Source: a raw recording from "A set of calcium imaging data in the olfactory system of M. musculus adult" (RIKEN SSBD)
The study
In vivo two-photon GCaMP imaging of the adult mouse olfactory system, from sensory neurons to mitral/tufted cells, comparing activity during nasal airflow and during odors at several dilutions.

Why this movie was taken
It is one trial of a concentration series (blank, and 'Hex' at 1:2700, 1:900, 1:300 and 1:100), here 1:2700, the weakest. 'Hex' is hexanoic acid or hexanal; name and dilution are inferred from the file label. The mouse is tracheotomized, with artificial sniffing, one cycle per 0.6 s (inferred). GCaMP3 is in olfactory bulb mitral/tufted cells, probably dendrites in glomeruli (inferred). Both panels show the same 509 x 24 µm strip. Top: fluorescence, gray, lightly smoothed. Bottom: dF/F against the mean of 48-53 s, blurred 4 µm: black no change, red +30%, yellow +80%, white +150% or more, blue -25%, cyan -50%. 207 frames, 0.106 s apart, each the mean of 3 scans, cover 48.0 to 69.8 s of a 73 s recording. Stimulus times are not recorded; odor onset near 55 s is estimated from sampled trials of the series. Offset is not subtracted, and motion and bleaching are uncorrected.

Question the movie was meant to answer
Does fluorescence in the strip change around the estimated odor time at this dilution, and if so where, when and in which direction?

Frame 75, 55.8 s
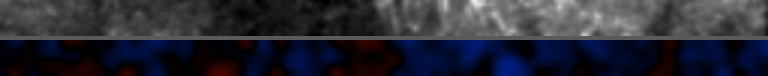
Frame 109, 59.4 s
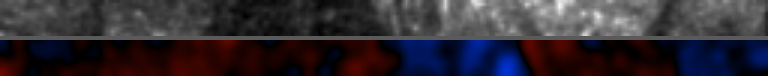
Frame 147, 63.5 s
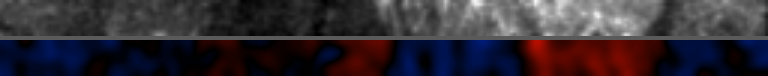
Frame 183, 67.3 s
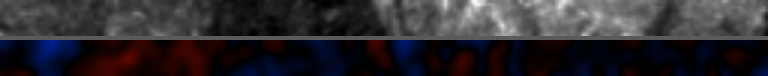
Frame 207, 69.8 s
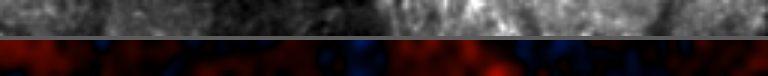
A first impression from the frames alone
Late mitral/tufted excitation after several seconds without clear excitation, at a time that hardly changes with dilution. Seen: the granular tufts dip from about 55.1 s, hover near or slightly above baseline from about 57 s, then rise steeply from about 61.2 s to about +36% near 61.9 s. Notes from the sampled trials: the peak falls at 61.7-62.1 s at all four dilutions and is absent in the blank. Inference: slow build-up to threshold should come earlier with more odor, so a timed event is more likely. That could be odor offset, release from inhibition, or an end-of-odor flow transient. A similar amplitude (+33 to +41%) over a 27-fold concentration range would also be unusual for direct receptor drive. There is one trial per dilution and odor offset is not recorded.

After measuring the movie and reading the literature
Late glomerulus activation, similarly timed at four odor strengths
In four of four odor trials in one mouse, one patch of olfactory bulb output dendrites stayed near its resting level for about six seconds after the odor seemed to arrive, then brightened for two to three seconds at nearly the same moment although the odor's labelled strength differed 27-fold; the odor ending is the likeliest but untested cause.

The cause of this event cannot be tested here: odor offset is not recorded, duration was not varied, and it is unknown whether the blank switched the same valve. What can be tested is the event, and it is there.

One bright granular patch, presumably the dendritic tuft of one glomerulus, dips slightly around the estimated odor time, then sits within about 8% of baseline for several seconds. Near 61.4 s it brightens over one or two sniffs to +36% at 61.86 s (frame 132), fading by about 65 s. It repeats in 4 of 4 odor trials: raw peaks +33 to +41% at 61.65-62.07 s, half-rises 61.38-61.71 s, in every sub-region tried. Sniff phase differs between trials, so the agreement is not a shared rhythm. The one blank has no event of comparable size.

Could processing produce it? Each frame averages three scans and the dF/F panel is blurred by 4 µm, far finer than this two-to-three-second, 70 µm event; the gray panel, which is only lightly smoothed, shows the same timing. Detector offset is unsubtracted, so amplitudes are approximate. Only 48-69.8 s of the recording is seen, which cannot create the event but hides earlier ones. Motion, saturation and repeated frames are excluded.

Several measurements pull the other way. Peak size is similar, but the event's mean varies 1.75-fold without dose order. A small ramp precedes it in 3 of 4 trials. The blank has weak bumps at the same time, here (+0.029 against +0.089 to +0.156) and in L1. Striated suppression halves at that moment in 2 of 4 trials but not in the other two, so wider disinhibition is neither shown nor excluded. Suppression of the right glomerulus is nearly flat from 1:900 to 1:100, so the effective dose range may be narrower than the labelled 27-fold.

Slow recruitment by odor should come sooner with more odor; it does not. An odor-OFF response is my best reading, about 60%, ahead of a flow transient (20%) and disinhibition (12%). The first interpretation, a timed event of unspecified cause, is partly supported.

OFF responses of mitral/tufted glomeruli are known; the nearest paper opened is PMC13066794, with others in PMC8474650 and PMC3578271. What remains new is the similar timing across a labelled dose series, which PMC13066794 names as untested, in one glomerulus of one mouse. The source paper was not reached and its Figure 6/S6 may plot these traces. Varying odor duration at fixed dose, with valve-matched blanks, would settle it.

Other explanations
1. Valve or flow transient at the end of odor, about 20%. For: fixed time; weak blank bumps at that time in this patch and in L1 (z 4.2 at 61.44 s). Against: the blank event is about a fifth to a third of the odor ones (0.029 against 0.089-0.156) and within its own fluctuations. Untested: whether the blank switched the same valve.
2. Release from lateral inhibition with no odor-end trigger in this glomerulus, about 12%; it could also be the mechanism of the OFF response. For: striated-area suppression halves at 61.2-62.2 s in 2 of 4 trials (1:2700 -0.095 to -0.045; 1:900 -0.093 to -0.046). Against: it does not lift in the other 2 (1:300 -0.065 to -0.064; 1:100 -0.035 to -0.054), and the right glomerulus stays suppressed in 4 of 4.
3. Slow receptor drive or facilitation, about 5%. For: ramp in 3 of 4; slow rises to hexanoic acid are known for glutamate input (PMC8059884). Against: no dose shift of timing; rise in one or two sniffs.
4. The delivered dose varied less than labelled (saturation, carry-over; descending file order), about 2% as the whole cause, but a real limit on the dose claim. For: right-glomerulus suppression is nearly flat from 1:900 to 1:100 (-0.096, -0.107, -0.109), and striated suppression goes the other way, weaker at higher dose (-0.090, -0.066, -0.034). Against: it is smaller at 1:2700 (-0.059).
5. Motion, focus, bleaching or display artefact, about 1%.

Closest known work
Nearest: PMC13066794 (passages opened). Mouse mitral/tufted glomerular dendrites, two-photon GCaMP6f, 5 s odor; offset excites or suppresses glomeruli, anticorrelated with ON activity, including rebound excitation after suppression. Same compartment and response kind. Differs: four other odors at fixed concentration, odor timing verified; it says scaling across concentrations remains to be tested. What is left as new here is only the dose series: similar timing at four labelled doses in one glomerulus.
PMC8474650 (passages opened): two-photon mitral/tufted glomeruli; 28/500 on-and-off, 2/500 off, 2/500 off-increase then suppression; these types not seen in sensory input. Same kind; no fixed-latency dose series in the passages read.
PMC3578271 (passages opened): OFF responses in juxtaglomerular neurons and 2% of glomerular regions; OFF latency grows with odor duration, the decisive test missing here. Interneurons, dye indicators.
PMC4219419 (passages opened): mitral cells occasionally show off-responses; none in almost 1000 external tufted cell-odor pairs.
PMC6397952 (passages opened): some M/T cells respond to concentration decrements, scaling with step size, not duration. Spikes; here size does not follow labelled dose.
PMC8059884 (passages opened): facilitating and suppressive glutamate and M/T responses; a rival mechanism.
PMC3610170 (passages opened): apparent offset responses can follow sniff bursts; unlikely here, with regular ~0.6 s modulation.
PMC11908152 (passages opened): non-monotonic and suppressed concentration responses; returned passages did not mention offset.

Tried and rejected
Rejected: motion (at most 0.4 px), duplicate frames, saturation, color-decoding error, global brightness change, and dependence on the ROI or the 4 µm blur. Shared sniff rhythm as the cause of a shared peak time: sniff phase differs between trials. Sought and not found: a dose-ordered latency shift (n = 4) and a blank event of equal size; a weak blank event is not excluded. Own earlier reading dropped: that the late excitation cannot be part of a wider release; striated suppression halves at that time in 2 of 4 trials. L1 considered as a second example: it rises at 61.2-62.2 s in 4 of 4 odor trials but fluctuates before odor and has a blank bump.

